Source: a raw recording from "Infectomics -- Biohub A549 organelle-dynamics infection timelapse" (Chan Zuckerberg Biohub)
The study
Live A549 human lung adenocarcinoma cells carrying fluorescent reporters are filmed in 3D over time by light-sheet fluorescence and label-free microscopy, with or without virus. With this marker the archive holds 45 dengue fields (MOI 5, five wells) and 9 uninfected control fields (one well).

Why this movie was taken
It is one of the dengue fields, collected as part of a systematic set and not chosen for what it shows; it may be uneventful. Left panel: fluorescence; green = G3BP1, a cytosolic protein that gathers in stress granules; magenta = pAL40, a viral infection reporter. From general knowledge, not the record, sensors of this kind are anchored in the endoplasmic reticulum and move into the nucleus once cut by the viral protease. Right panel: label-free phase of the same field, one plane. 67 frames, 30 min apart, from 5 h to 38 h after infection (taking the archive's 'hours post perturbation' as the first frame); 0.227 µm per pixel. Frame 42 is empty (black). Fluorescence is a projection that may miss part of the cells' depth, shown at gamma 0.7 with fixed contrast; the brightest parts can saturate. Bleaching, drift and focus are uncorrected.

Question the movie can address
Do the distributions of G3BP1 and the reporter, and the cells' shape and number, change during the recording, and if so when and in which cells?

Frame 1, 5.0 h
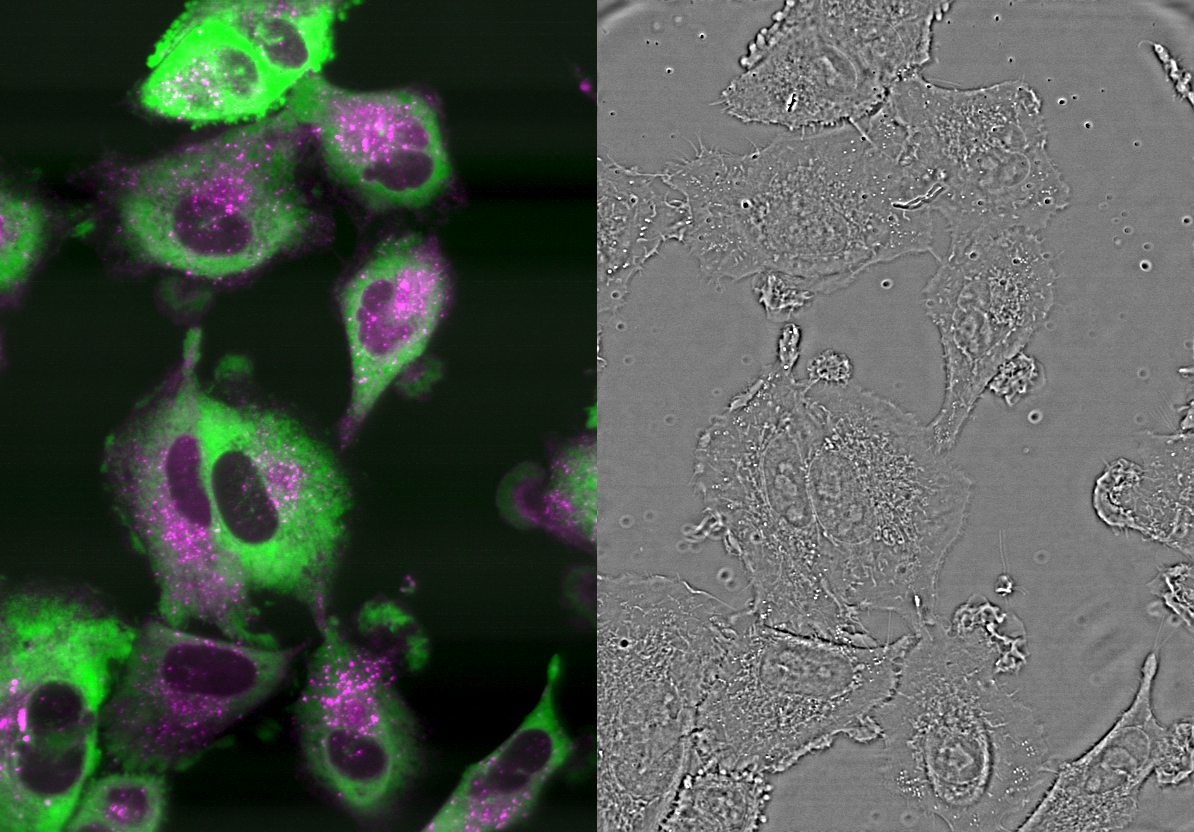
These are A549 lung epithelial cells five hours after exposure to dengue virus. In other work, dengue enters by endocytosis, releases its RNA from acidified endosomes and translates it at the ER, where the viral protease NS2B-NS3 cuts the polyprotein. A sensor of the kind pAL40 probably is would be cut there too, freeing its fluorescent part to enter the nucleus. G3BP1 is an RNA-binding protein that normally stays dispersed in the cytosol. When translation initiation stalls and mRNAs leave polysomes, it condenses with them into stress granules, a response dengue is reported to dampen. The movie can therefore ask which cells show protease activity, and whether G3BP1 condenses before, after or without it.

For now the cells look unstressed. G3BP1 fills the cytoplasm diffusely and is excluded from nuclei, with no clear granules; its level differs widely between cells, probably reflecting reporter expression. pAL40 lies mostly in puncta clustered beside nuclei, perhaps sensor in endomembranes or lysosomes. Nuclei carry only a faint haze, stronger in one of two touching central cells than in its neighbour, so this is a baseline rather than evidence of infection. Most cells are flat and spread with thin peripheral processes, though a few blebbed, detached-looking bodies suggest some earlier death.

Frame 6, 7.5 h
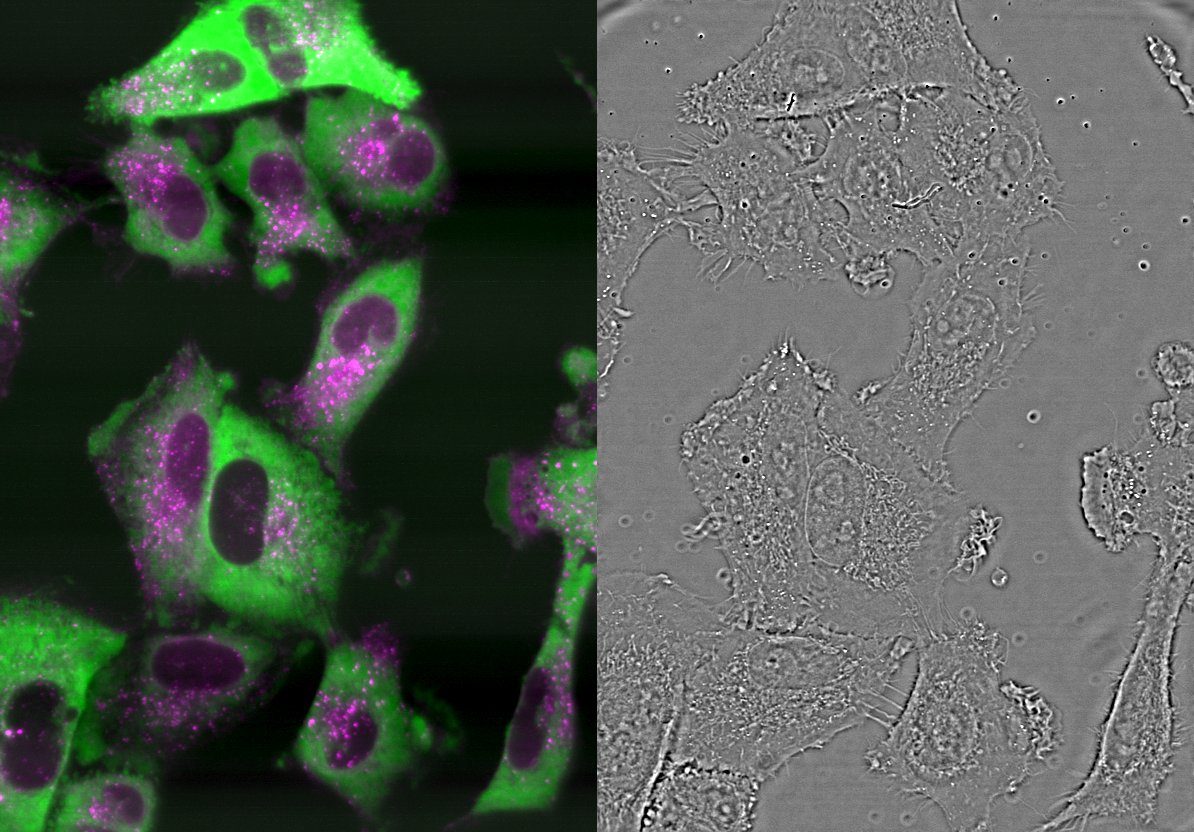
One cell beneath the brightest upper cells divides, so at least part of this population still cycles normally. It is flat with an intact nucleus at 6.0 h. By 6.5 h it has rounded up on radiating retraction fibres, and the clear G3BP1-free nucleus is gone, leaving only a small dark centre that is probably condensed chromosomes. By 7.0 h two daughters are respreading, and at 7.5 h each has a nucleus that again excludes G3BP1, with pAL40 puncta beside it. Because the nuclear envelope opens in mitosis, nuclear pAL40 haze in these daughters could come from mixing and would not by itself show protease activity.

Elsewhere the left cell of the central pair withdraws its long process by 7.0 h while cells keep crawling. G3BP1 remains diffuse, and no nucleus clearly gains pAL40. Several bodies I called possible dead cells change or vanish within half an hour, so some are more likely ruffling protrusions of live cells.

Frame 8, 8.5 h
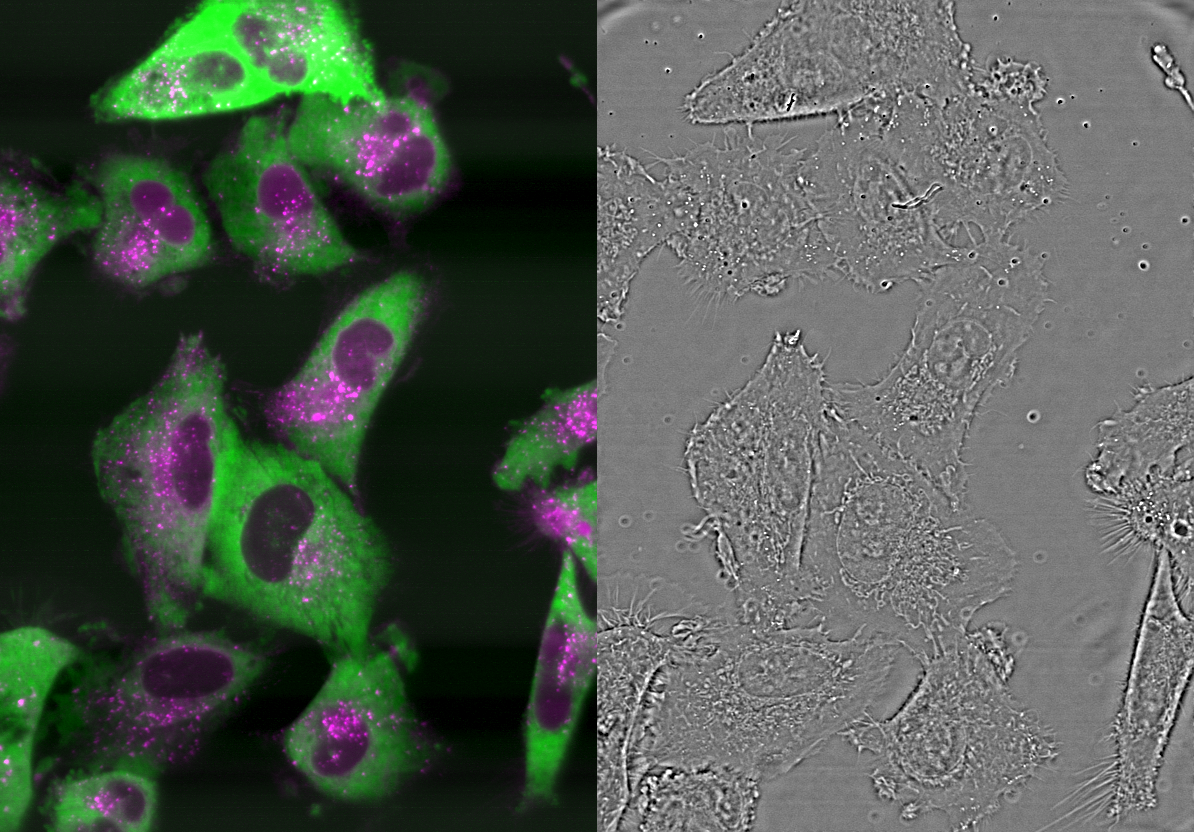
The cells are still crawling and remodelling their edges, with no stress response and only a first hint of infection. The right cell of the central pair slides away from the middle of the field, and its nucleus changes from oval to kidney-shaped. Its pAL40 puncta sit in the hollow, and the neighbour above has a similar notch beside its large puncta. This is probably where the centrosome gathers Golgi and endolysosomes, which would fit the puncta being endomembrane cargo, though the movie carries no organelle marker to confirm it.

The left cell of the pair pushes out a rounded knob at 8.0 h and resorbs it by 8.5 h, reversible blebbing rather than death. The elongated cell at the right thins its link to its neighbour and leaves retraction fibres at its lower end. The large lower-left cell pulls back onto retraction fibres by 8.5 h, and the part still in view no longer shows a G3BP1-free nucleus, so it may be rounding up for mitosis.

G3BP1 stays diffuse. Nuclear pAL40 stays at baseline in most cells, including the central pair, which keeps its original difference. In the elongated right-hand cell, however, the nucleus is darker than the cytoplasm until 7.5 h and stands out faintly by 8.5 h, perhaps the first freed sensor arriving there.

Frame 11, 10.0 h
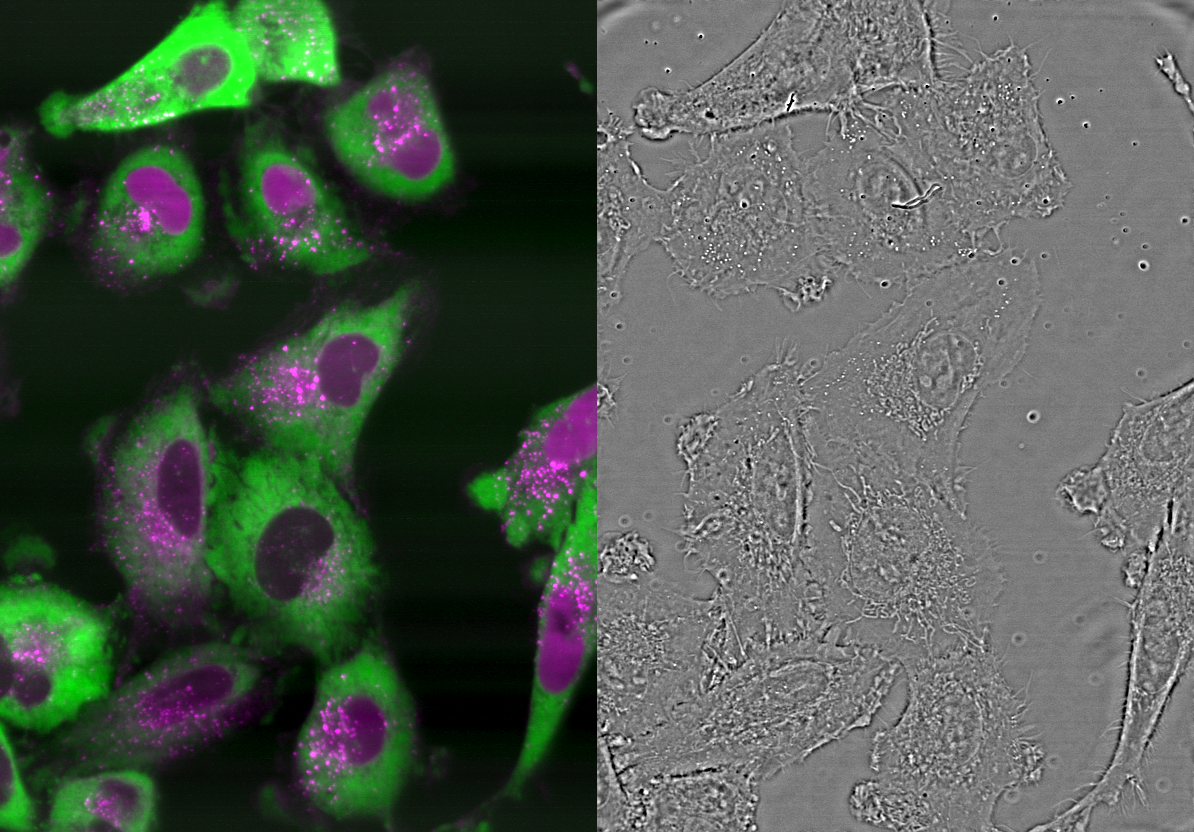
PAL40 is now building up in the nuclei of a subset of cells, the first clear change here that looks like infection. In the elongated cell at the right and one of the two sisters born at 7.0 h beneath the brightest upper cells, nuclear pAL40 about doubles between 8.5 and 10.0 h. The other sister and the elongated cell's neighbour at the field's edge rise too, and the upper-right cell follows more weakly. The right central cell stays dark, so a field-wide illumination change is unlikely. If the sensor works as assumed, NS2B-NS3 has accumulated enough in these cells to free its fluorescent part for nuclear import. Mixing at mitosis does not readily explain this, since the sisters' strongest rise comes more than two hours after they divided, and the elongated cell keeps an intact nucleus throughout.

Another division probably occurs at the left edge. The large lower-left cell is smooth-edged on retraction fibres without a visible nucleus at 9.0 h, respreads with a small irregular nucleus by 9.5 h, and has a similarly bright cell beside it at 10.0 h.

G3BP1 stays diffuse and out of the nuclei, with no clear stress granules, so reporter entry begins without visible condensation. The rising cells remain spread and motile, and the two brightest upper cells pull apart, so early infection has not obviously stopped movement.

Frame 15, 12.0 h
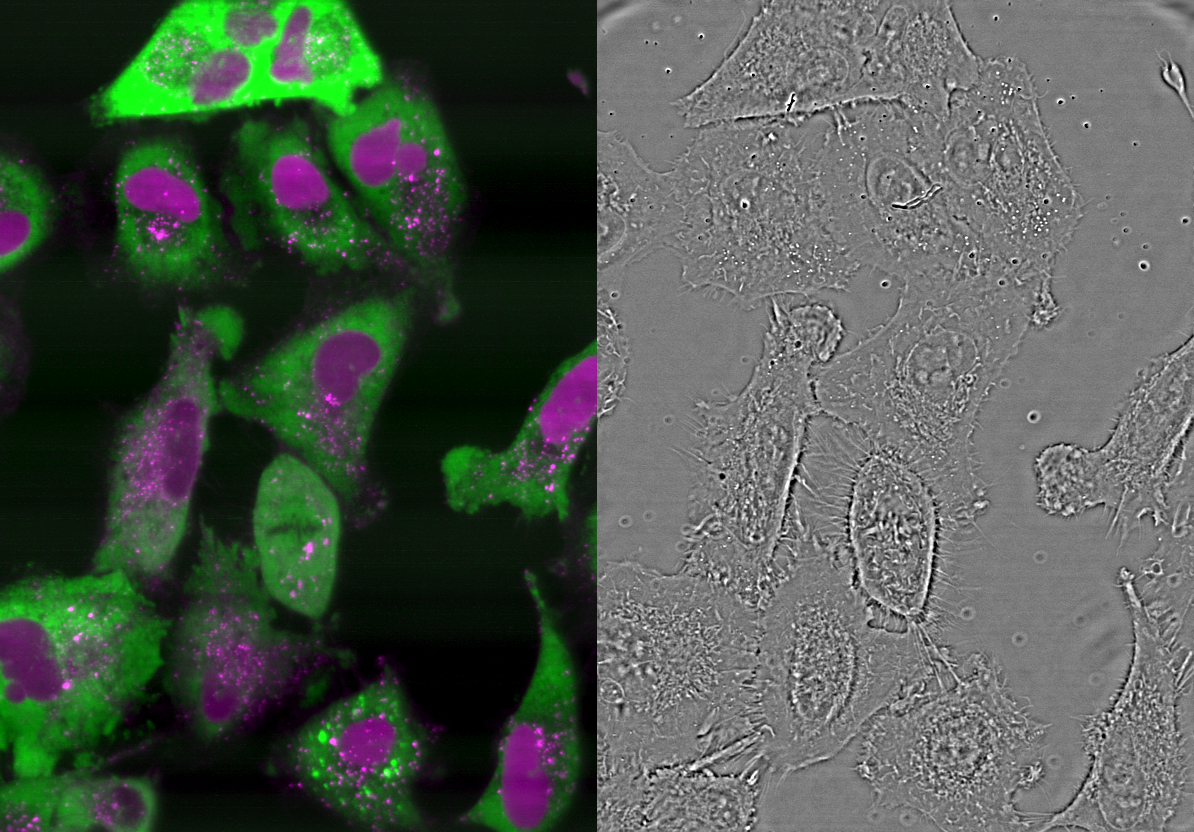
Stress-granule assembly has begun in one cell, near the bottom of the field beneath the dividing central cell. G3BP1 there is still largely diffuse at 11.0 h, breaks into many small foci at 11.5 h, and by 12.0 h sits in fewer, larger bodies in a dimmer cytosol, as expected if condensates draw in soluble protein and fuse. The cell's nucleus already carried moderate pAL40, so reporter entry preceded condensation. Yet the right-hand and upper cells with stronger nuclear pAL40 keep G3BP1 diffuse, so protease activity alone does not predict granules; stalled translation, perhaps through PKR sensing viral RNA, is a guess.

Nuclear pAL40 also spreads to the cell above the central pair, the brightest upper cells and the large lower-left cell, suggesting staggered infection.

Division continues: one bright upper cell splits at 10.5 h and its daughters respread. The right central cell, still low in nuclear pAL40, loses its nucleus by 12.0 h, and a G3BP1-excluding bar marks a probable metaphase plate.

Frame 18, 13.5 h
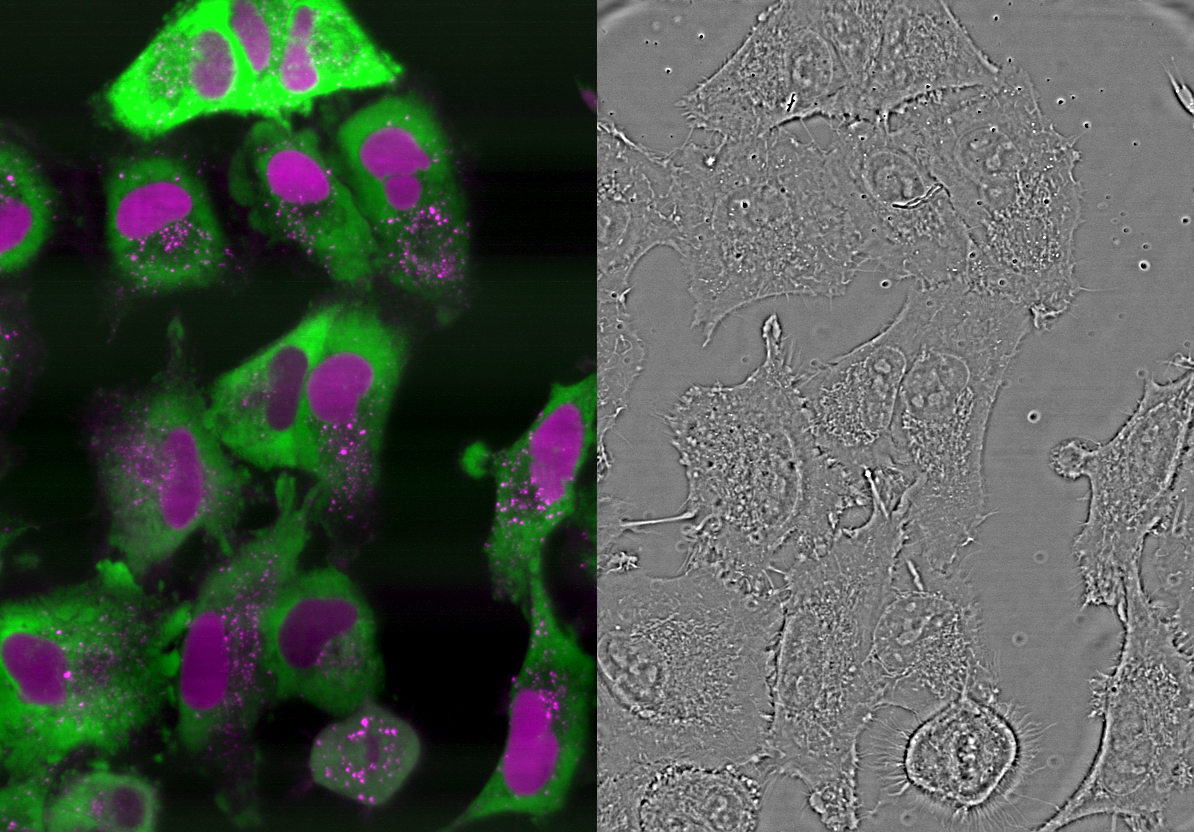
The cell that had assembled stress granules dissolves them and enters mitosis. Its G3BP1 still sits in a few large bodies at 12.5 h, but by 13.0 h it is smooth throughout the cytoplasm and the nucleus has lost most of its pAL40. By 13.5 h the cell is round on retraction fibres with a G3BP1-excluding central bar, probably the metaphase plate. The pAL40 loss fits leakage through an opening nuclear envelope. In other cells, the kinase DYRK3 dissolves condensates at mitotic entry; something similar may act here, or the stress may already have passed. The granules therefore lasted only about 1 to 1.5 h, and linking them to infection is less secure.

The right central cell has divided by 12.5 h. Its daughters respread with diffuse G3BP1, one pressing against the cell above, and their nuclei stay low in pAL40. In undivided neighbours, including the left central cell, nuclear pAL40 keeps rising, so apparent protease activity continues to spread without new granules.

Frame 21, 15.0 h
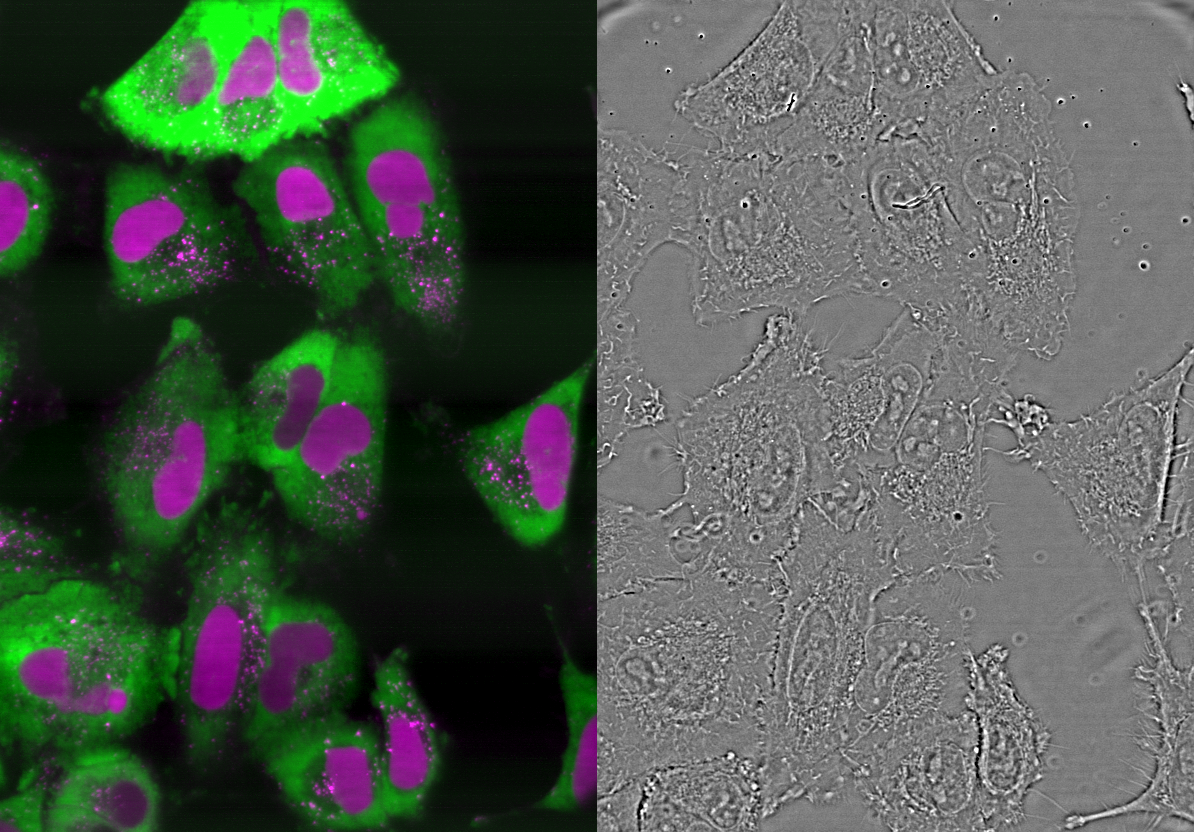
The cell that dissolved its stress granules completes division, and its daughters quickly reload their nuclei with pAL40. By 14.0 h it has split into two small daughters. At 14.5 h both nuclei again stand out, and by 15.0 h they match many undivided neighbours, which supports my reading that the mitotic loss was leakage through an open envelope. The freed sensor was probably inherited and re-imported, perhaps with fresh cleavage adding to it. The right central cell's daughters remain dimmer, as their mother was, so division alone does not set the nuclear level.

G3BP1 stays diffuse in the new daughters, with no granules re-forming, so the stress has passed or the response is being restrained.

The two elongated right-hand cells draw apart: their link thins, the upper one contracts into a triangle and the lower one moves toward the field's edge. The large lower-left cell's nucleus becomes lobed by 14.5 to 15.0 h, possibly deformed by the cytoskeleton. The cell stays spread, so this is not clear evidence of death.

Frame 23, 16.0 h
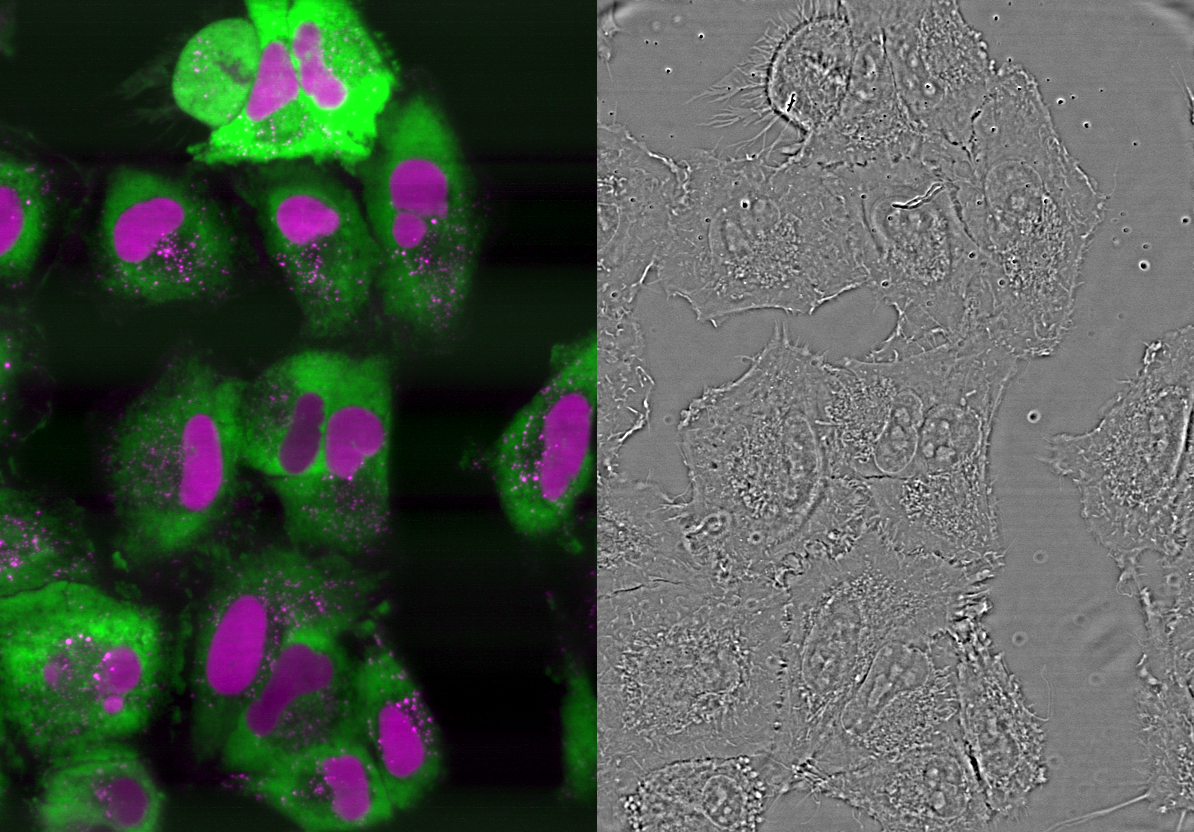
A third pAL40-positive cell enters mitosis, so apparent protease activity still does not block the cell cycle here. The leftmost of the bright upper cells is flat at 15.5 h, with an intact nucleus that carries less pAL40 than its two neighbours. By 16.0 h it has rounded on long retraction fibres, the nuclear pAL40 has dispersed, and a small irregular zone excluding G3BP1 probably marks condensed chromosomes. The abrupt loss again fits envelope breakdown rather than lost reporter.

The large lower-left cell's nucleus goes beyond lobing: it appears as separate bodies by 15.5 h, dimmer by 16.0 h, with pAL40 puncta between them. Severe constriction, fragmentation or a nucleus partly outside the projected depth could explain this; the cell remains spread, without apoptotic blebbing.

The daughters of the former stress-granule cell keep flattening, and the triangular right-hand cell retracts its lower tail and broadens. G3BP1 stays diffuse throughout, with no clear new granules.

